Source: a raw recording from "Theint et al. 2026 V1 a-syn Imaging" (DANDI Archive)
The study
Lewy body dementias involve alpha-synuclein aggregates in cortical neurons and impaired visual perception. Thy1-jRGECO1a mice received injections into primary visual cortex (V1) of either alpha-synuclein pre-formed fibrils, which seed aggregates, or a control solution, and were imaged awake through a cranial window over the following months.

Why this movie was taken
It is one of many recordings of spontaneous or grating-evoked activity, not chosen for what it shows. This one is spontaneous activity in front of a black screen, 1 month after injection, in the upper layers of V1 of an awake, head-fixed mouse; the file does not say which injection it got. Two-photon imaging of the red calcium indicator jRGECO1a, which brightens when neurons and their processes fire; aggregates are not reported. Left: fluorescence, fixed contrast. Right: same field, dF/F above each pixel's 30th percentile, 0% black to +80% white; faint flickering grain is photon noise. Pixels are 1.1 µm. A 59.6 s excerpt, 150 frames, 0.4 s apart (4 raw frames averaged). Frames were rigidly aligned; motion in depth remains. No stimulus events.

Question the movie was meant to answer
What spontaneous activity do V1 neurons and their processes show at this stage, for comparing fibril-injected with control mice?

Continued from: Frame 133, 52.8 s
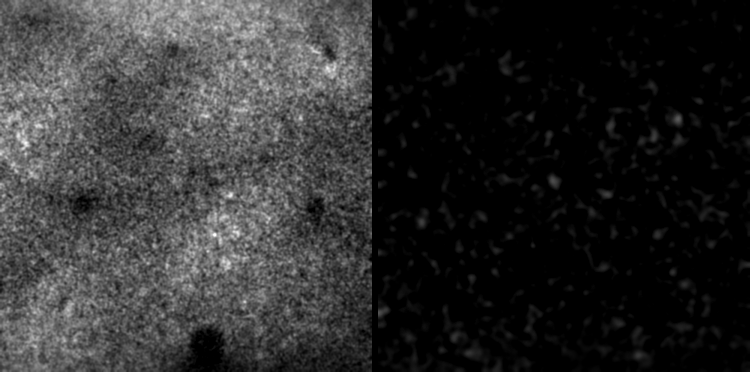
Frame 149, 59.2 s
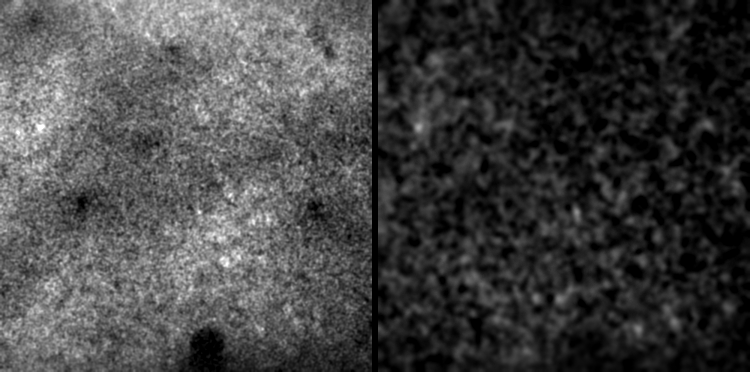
The network leaves its silence through sparse local firing, then ends with weak, diffuse activity. At 54.0 s a compact lower-centre neuron and two cells near one margin, about 38 µm apart, are active; all are near rest by 54.8 s, even as the neuropil brightens. The stronger marginal cell returns at 56.0 s, when the neuropil is dim, and fires again from 56.8 to 57.6 s, fading by 58.4 s. Its return to the same spot, out of step with the diffuse signal, shows repeated bursts in one neuron. Its neighbour joins only weakly and late, at 57.6 s, so the two share drive partly at most.

On the opposite flank a neuron jumps to nearly 100% above baseline at 57.2 s, halves by 57.6 s and is at rest by 58.0 s, a clear single burst with indicator-like decay. Several lower-central cells flash at 57.6 s, and one neuron near the lower edge fires at 58.4 s.

The neuropil dips at 58.8 s and is about 10% up at 59.2 s, when only a weak cell near, but not at, the recurring one stands out. This sparse activity alone cannot reveal which injection was given.

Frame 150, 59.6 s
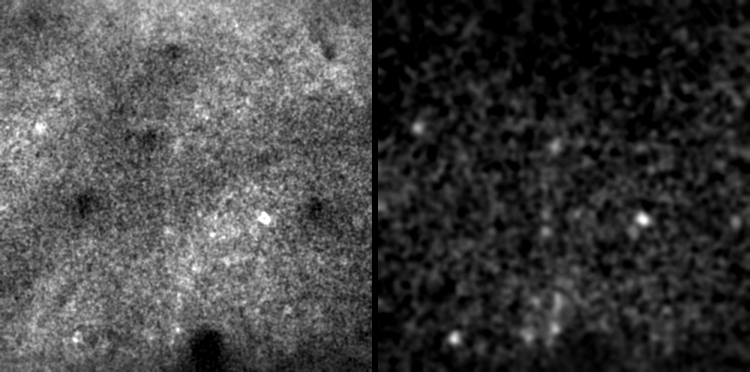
The network ends the excerpt with a sudden, sparse set of active neurons over a neuropil that stays about 10% above baseline. Right of centre, one cell body jumps from near baseline to almost 60% within 0.4 s. It is the neuron that held the long plateau at 1.6–2.8 s and fired again at 39.6–40.0 s, so it is a recurring cell. A second neuron rises by a similar amount in the lower corner on the opposite side. Calcium entry during a short burst of spikes could brighten jRGECO1a this quickly, and the two are far apart, so diffuse input alone does not explain them. The weak marginal cell from 59.2 s persists, which makes noise less likely there.

A loose row of faint spots also appears from the centre down to the large vessel, within a band of slightly raised neuropil. One spot lies at a cell that fired at 14.0 and 56.8 s, so the row may be several neurons and their dendrites weakly active together, and not one process. With no later frame to show decay, these events remain probable firing.

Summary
This plane, probably in layer 2/3, holds many ring-shaped neuronal cell bodies, about 10–13 µm across with dark nuclei, in an unresolved neuropil. Single frames are too noisy to show most of them at rest, but averaging and bright events do. Firing admits calcium and brightens jRGECO1a, which in V1 of Thy1 mice halves in only 110–180 ms (PMC6181368). From near rest, neighbouring neurons fired in turn at 0.4–2.8 s, while the brain probably moved at 1.6–2.0 s. Activity then passed among scattered cells: of about 58 clearly responsive sites, fewer than two were active in an average frame, and most bouts lasted one frame. The longest large event was a marginal neuron, high from 4.0 to 6.8 s. It kept firing in bouts until about 22 s and then stayed almost silent. Other cells recurred, including the neuron of 1.6–2.8 s, back at 40 and 59.6 s. The neuropil swung between about 10% below and 16% above baseline, often within 0.4 s, with its deepest dip at 52.0 s.

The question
Largely descriptive. At this stage V1 neurons show sparse, brief, mostly asynchronous firing, with some shared events (4.0, 28.8 s), over a fluctuating neuropil. More cells were active early: about 2.8 sites per frame in the first third, then 1.2 and 1.0. The best evidence is the sustained firing at 4.0–6.8 s, the burst with clear decay at 57.2–58.0 s and the recurring marginal cells. Resting cells and vessels lost contrast clearly only around 1.6–2.0 s, so the later field-wide drops (14.8, 27.6, 52.0, 52.8 s) are not explained by an evident loss of focus. Whether the swings are neuropil calcium or movement-linked light changes is unresolved: in a steadier recording from another mouse, no frame-to-frame jump exceeded 10%, against 11 here. Frames of 0.4 s are slow for this indicator, so spike order and short bursts are poorly resolved. With one animal and an unknown injection, the movie cannot compare fibril-injected with control mice or reveal any effect of alpha-synuclein.

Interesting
1. One neuron dominated and then fell silent: it was clearly raised in 38 of the first 56 frames and in 1 of the remaining 94, while its resting fluorescence largely persisted. A lapse in its drive is likely; slight movement of the cell relative to the plane is possible. Confidence is moderate. A longer recording with pupil and running would show whether such states return.

2. Neighbouring neurons had partly shared schedules. Two cells 24 µm apart fired together at 18.0–18.4 s but exchanged leadership by 20.8 s, and two cells 35 µm apart overlapped only at 6.0–7.2 s. Common input with different weights could explain this, although a shared neuropil signal raises such correlations. Confidence is moderate. Faster imaging with neuropil subtraction would test it.

3. The neuropil and the cells were only loosely linked. More cells were active when the neuropil was bright (correlation about 0.4), yet strong events also occurred when it was dim (19.2, 39.2, 56.0 s). Confidence is moderate for the dissociation and low for its cause. A calcium-insensitive second fluorophore would separate diffuse input from movement.

